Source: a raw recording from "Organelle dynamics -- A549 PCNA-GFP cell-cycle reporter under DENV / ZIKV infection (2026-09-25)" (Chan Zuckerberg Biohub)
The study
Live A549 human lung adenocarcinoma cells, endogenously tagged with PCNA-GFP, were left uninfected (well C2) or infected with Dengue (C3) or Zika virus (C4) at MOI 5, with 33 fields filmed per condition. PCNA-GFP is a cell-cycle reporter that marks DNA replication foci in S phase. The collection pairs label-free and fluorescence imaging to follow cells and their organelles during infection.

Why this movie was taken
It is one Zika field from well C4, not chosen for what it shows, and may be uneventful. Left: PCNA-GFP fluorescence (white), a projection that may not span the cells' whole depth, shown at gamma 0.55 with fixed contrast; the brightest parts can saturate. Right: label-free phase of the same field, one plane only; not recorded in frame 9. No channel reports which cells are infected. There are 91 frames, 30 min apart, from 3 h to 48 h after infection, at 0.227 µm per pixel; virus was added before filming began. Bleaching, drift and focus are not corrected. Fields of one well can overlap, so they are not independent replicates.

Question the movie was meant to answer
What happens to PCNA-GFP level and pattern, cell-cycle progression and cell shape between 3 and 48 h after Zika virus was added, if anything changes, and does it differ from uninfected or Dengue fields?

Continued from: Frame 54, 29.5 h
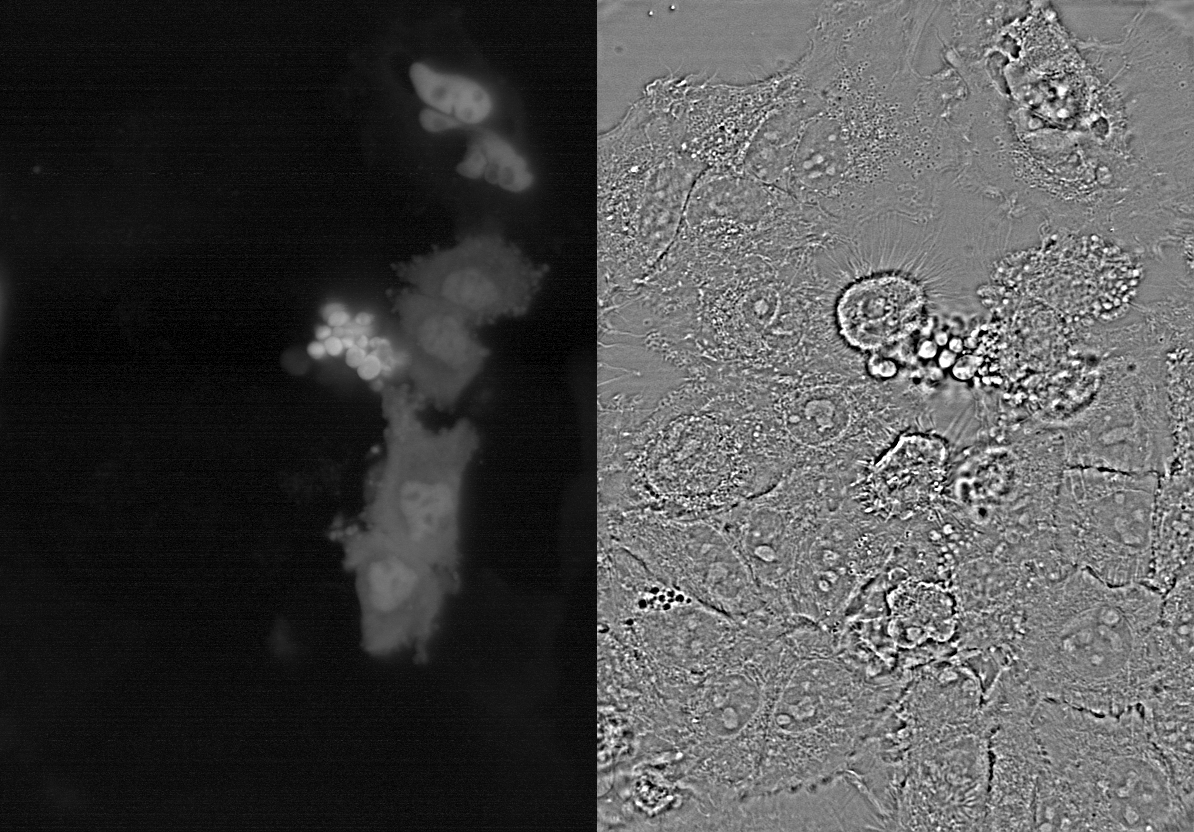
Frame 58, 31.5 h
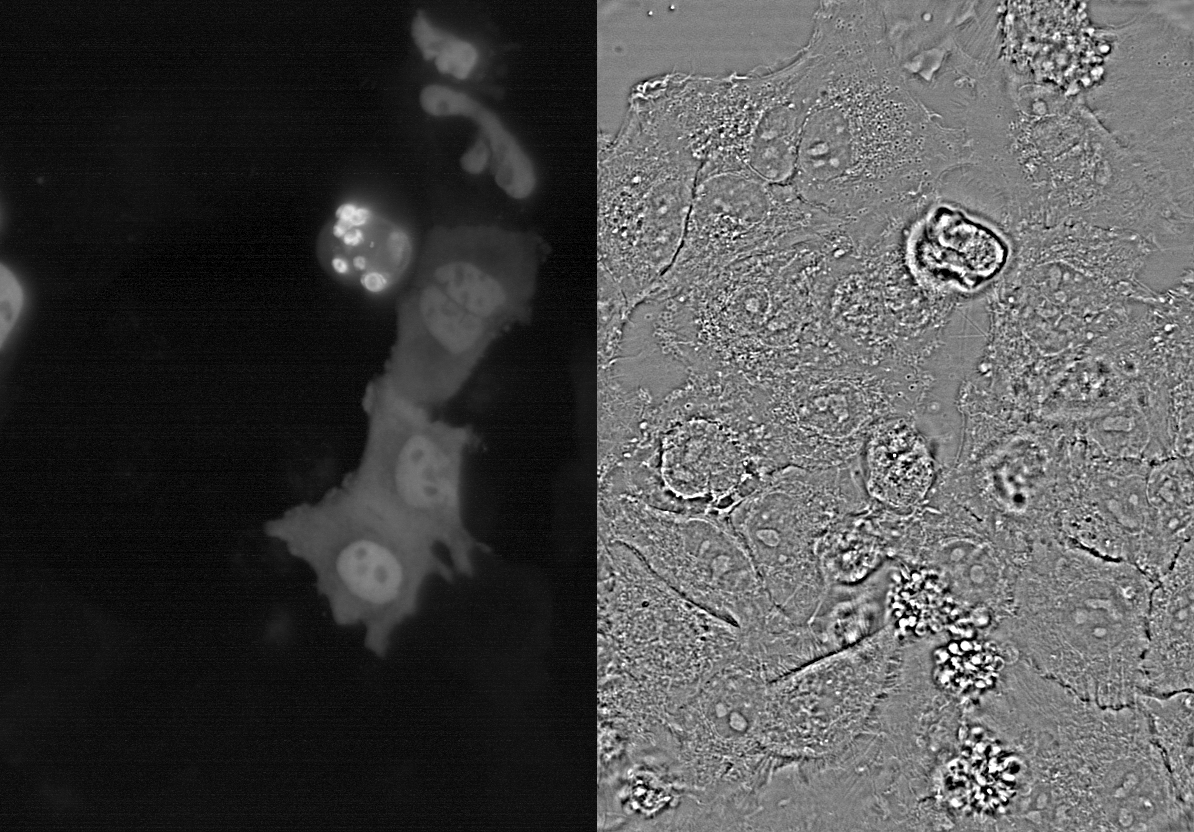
Death is accelerating while newly divided cells recover. The upper of the two older, top labelled cells erupts into blebs by 31.5 h as its PCNA-positive nucleus becomes ragged and loses its clear nucleolar gaps, an apoptosis-like collapse within about 30 min. Two apparently unlabelled cells also bleb: one near the bottom from 30.5 h, and one mid-sheet from 31.0 h, which gives two blebbing clusters by 31.5 h. A Zika contribution grows more plausible but still needs the uninfected comparison.

The dumbbell cell's corpse goes from a cluster of bodies to a smooth sphere by 30.5 h, with bright rings in a dim interior. Swelling toward secondary necrosis is likely, with PCNA held around condensed fragments, though engulfment by a neighbour is possible. The unlabelled cell rounded beside it is gone by 30.0 h without a visible split, so its mitosis stays unconfirmed.

The lower daughters spread and regain nucleolar gaps. The upper pair's nuclei now abut within a shared outline; because the two bodies were separate at 29.0 h, the spreading sisters probably overlap rather than having failed cytokinesis. The surviving top nucleus stretches sharply, as the dumbbell did.

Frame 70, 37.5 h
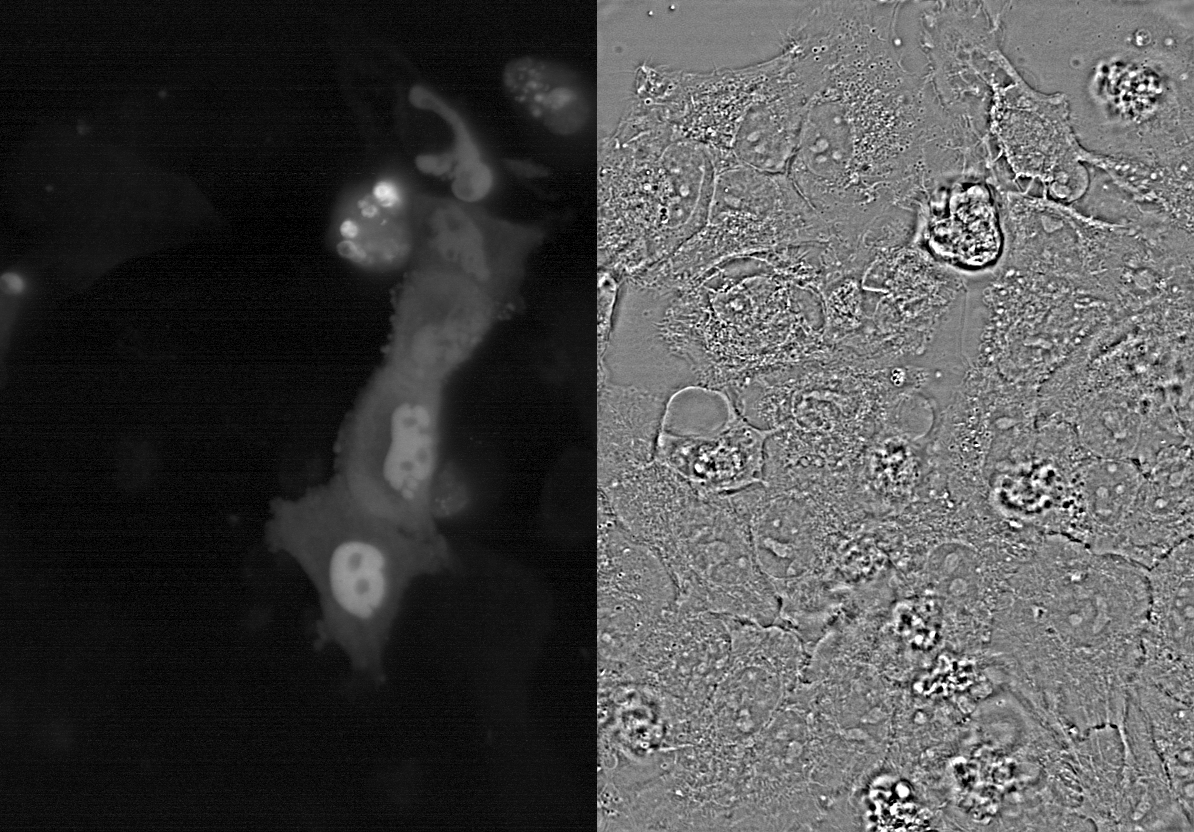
Death now outpaces division. Only one probable mitosis is clear from 31.5 to 37.5 h: a faintly labelled cell contracts into two lobes at 32.0 h and is flattening by 32.5 h, as expected of cytokinesis. An unlabelled mid-sheet cell, its nucleus ringed by granular material and curved ridges, contracts from 34.5 h and by 37.5 h is a compact remnant with a large clear blister. Membrane ballooning after apoptosis is likely. Zika forms perinuclear ER replication sites, but phase cannot identify them. Another cell has a similar ring. The blebbing top cell condenses into a corpse, and a second PCNA-positive body joins it, another cell or a fragment.

By 32.5 h a boundary divides the upper daughters' cytoplasms, which hold different PCNA levels, so their cytokinesis was complete. The lower of them loses nuclear contrast by 33.5 h and barely recovers, suggesting envelope leakage or poor import. Its sister's nucleus becomes curved.

The other two daughters retain or gain nuclear PCNA without foci, consistent with G1, though one nucleus elongates and becomes lobed. The stretched top nucleus survives as a thin-bridged dumbbell, so such deformation is not promptly lethal.

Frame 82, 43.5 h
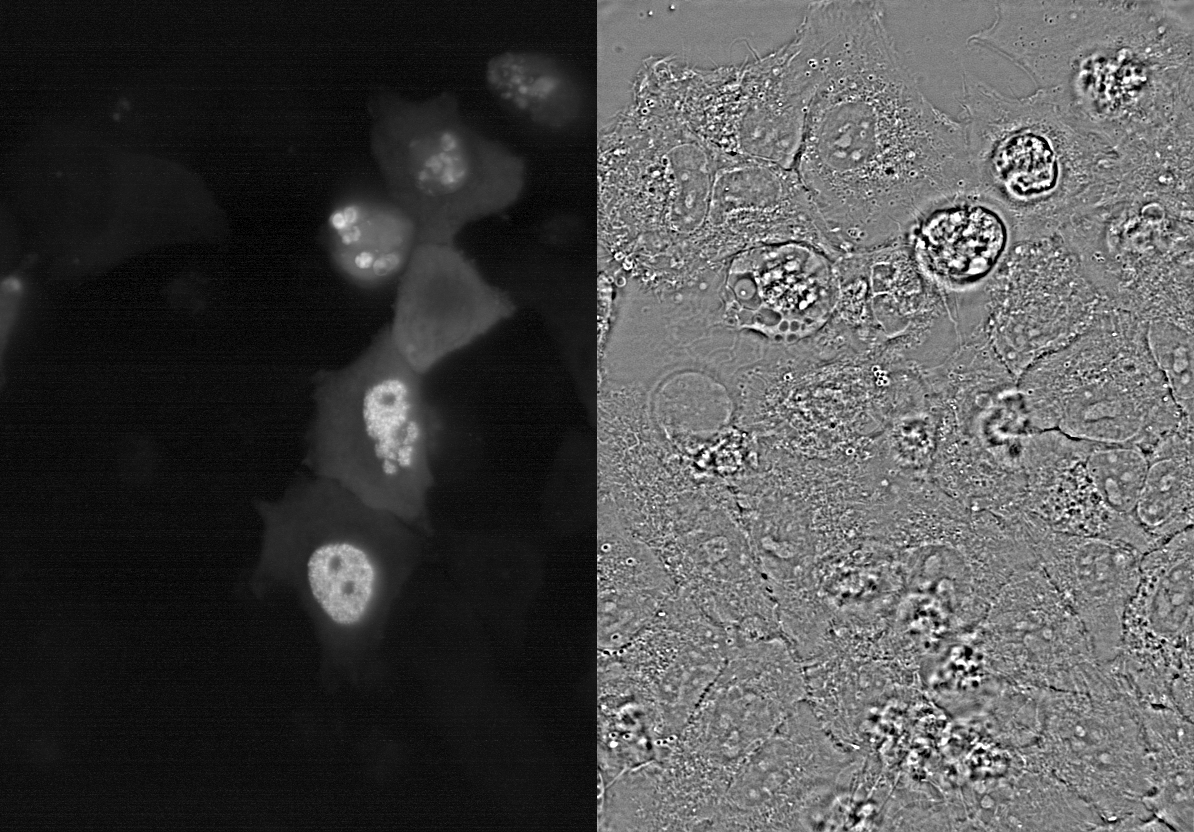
Two sister G1 cells now enter S phase while death spreads around them. The lowest nucleus, smooth at 37.5 h, has dense fine foci by 38.0 h, about 9 h after its division, and keeps them to 43.5 h. Its lobed sister first loses nuclear PCNA to its cytoplasm at 39.0 h, its nuclear-to-cytoplasmic ratio falling from about 3.7 to 2.0 by 39.5 h while it stays flat, so its envelope probably ruptured. Foci stand out by 40.5 h over a still-depleted nucleoplasm, as expected if chromatin-loaded clamps resist leakage, and the nucleus refills by about 42.0 h. It stays knobbly, perhaps herniated. The cell above never regains nuclear contrast and shows no foci.

The thin-bridged top cell fragments by 39.0 h and condenses into a sphere lying over its neighbour's flat cytoplasm, so its deformation did precede death, as in the first dumbbell. The second unlabelled ringed cell collapses by 41.0 h, then swells with vacuoles. Another unlabelled cell blebs near the bottom by 41.5 h. Perinuclear remodelling followed by death in both ringed cells suits Zika, though infection remains unproven.

Mitosis has not stopped. Two faintly labelled cells near the bottom round up by 41.0 h, one with a metaphase plate, which splits into two by 41.5 h.

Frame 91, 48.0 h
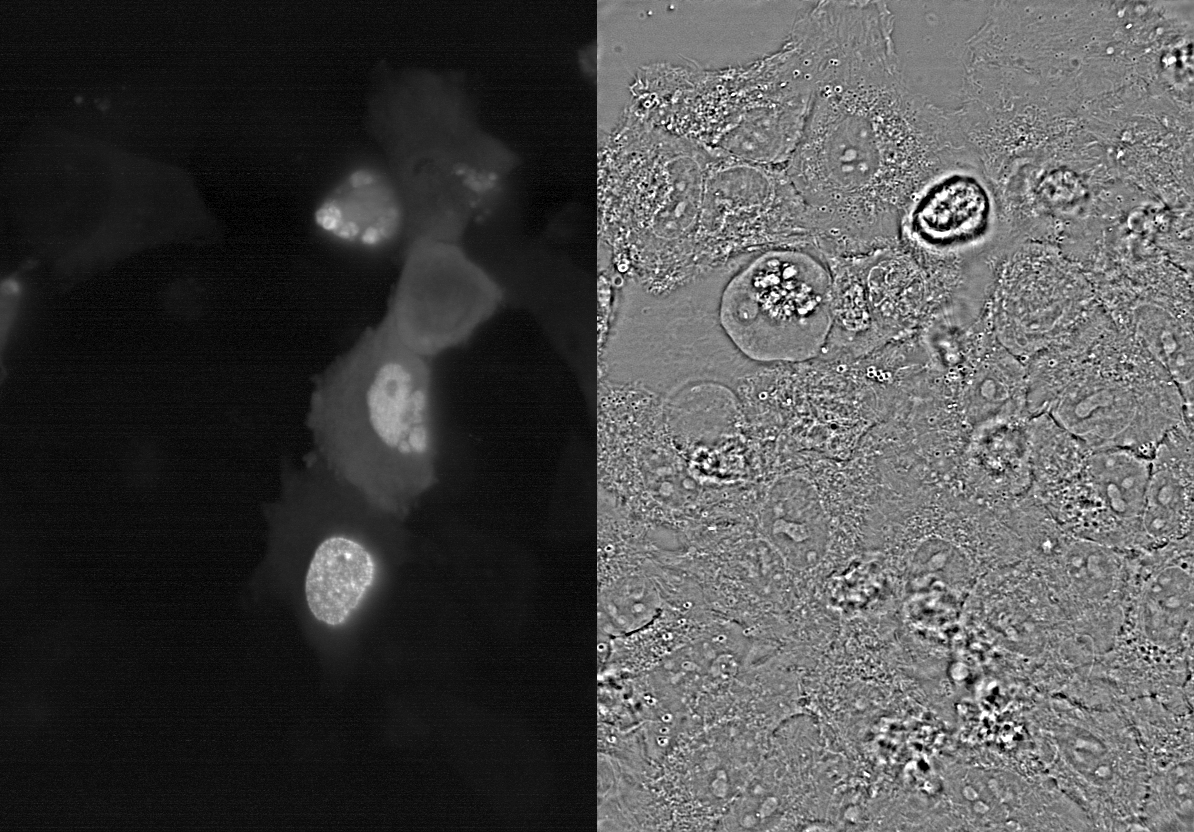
Division, replication and death still coexist at the end of the movie. An unlabelled mid-sheet cell is round at 45.0 h, with retraction fibres and a probable metaphase plate across its middle. By 45.5 h a new cleft separates two flattening cells in its place, so it probably completed division.

The lowest nucleus moves toward mid-S, about 10 h after its first foci: its nucleolar gaps shrink and a bright PCNA cluster appears by 48.0 h. Its knobbly sister loses nuclear brightness and distinct foci, mostly between 44.0 and 45.5 h as its cytoplasm brightens, so renewed leakage is likely, although unloading or focus may contribute. The cell above still lacks nuclear PCNA enrichment, and phase now shows perinuclear ridges resembling those of the two ringed cells that died. Viral ER remodelling is possible.

The second ringed cell balloons into a clear blister, as the first did. The thin-bridged cell's corpse loses refractility and most PCNA-GFP between 45.0 and 46.0 h, suggesting secondary lysis. Zika imposes no field-wide cycle block here; its role in the late deaths needs the uninfected comparison.

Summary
PCNA-GFP shows where each labelled A549 cell is in its cycle. The clamp gathers into foci where DNA replicates, disperses when replication ends, and fills the cell when the nuclear envelope breaks down. Early on, cycling looked intact: two cells finished S phase and divided by 6.5 and 8.5 h, within about 1 to 2.5 h of their last foci. Their daughters rebuilt nuclei and spread. G1 cells started replicating at 5.5, 12.5 and 14.0 h, and these three S phases lasted about 13 to 15 h, much like two in uninfected fields (about 13.5 and 15 h). Two of these cells divided by 29.0 h. The third stayed in G2 for about 8 h, its nucleus deformed into a dumbbell, and fragmented at 29.5 h. Apoptosis-like deaths began around 19.0 h, clustered at 26 to 27 h and continued, some ending as ballooned or lysed corpses. Two sisters still entered S phase at 38.0 to 40.5 h, and cells still divided near 32.0, 41.0 and 45.0 h.

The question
Partly answered. PCNA-GFP pattern changes chiefly follow the cell cycle (3.0, 9.0, 20.0 and 48.0 h). Other changes reflect probable envelope leakage or death, and dimming often means redistribution, so no field-wide loss of PCNA is established. There is no uniform G1/S, S, G2 or mitotic block, as divisions at 29.0, 41.0 and 45.0 h and new S phases near 40 h show. One cell had a clear G2 delay. Cell shape changes most late, as cells round, bleb, fragment and balloon (29.5, 37.5 and 48.0 h), and mitoses become fewer, but not absent, after 29.5 h. Sampled frames of three uninfected fields show very few corpses, while a second Zika field and one Dengue field accumulate many, the Dengue field somewhat later. The late deaths therefore go with infection and are not peculiar to Zika. With one well per condition, few fields and no infection marker, this cannot assign any single death to virus or exclude a well effect. A549 cells are reported to undergo apoptosis 48 h after high-dose Zika infection (PMC7349056).

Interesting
1. Several flat interphase cells lose nuclear PCNA to the cytoplasm (14.5, 16.5, 33.5 and 39.0 h). The 16.5 h cell dies within hours; the 14.5 h cell recovers, but is the thin-bridged cell that fragments by 39.0 h. Envelope rupture is likely for most, though impaired import could explain the 33.5 h case. At 40.5 h, foci stand out over a depleted nucleoplasm, so chromatin-bound clamps may resist leakage. Test with an NLS reporter, a cGAS or BAF rupture marker and Zika staining.

2. Two dumbbell nuclei preceded fragmentation, by 29.5 and 39.0 h. Squeezing may damage DNA, or early dying may deform the nucleus. The sequence is clear, the cause uncertain. Test with γH2AX and caspase reporters, and by relaxing contractility.

3. Two unlabelled cells with granular perinuclear rings collapsed and ballooned (37.5 to 48.0 h), and a labelled cell lacking nuclear PCNA enrichment later showed similar ridges. Viral ER remodelling is plausible, with low confidence. Test with ER and Zika NS3 or dsRNA labelling, electron microscopy, and blinded scoring against uninfected and Dengue wells.

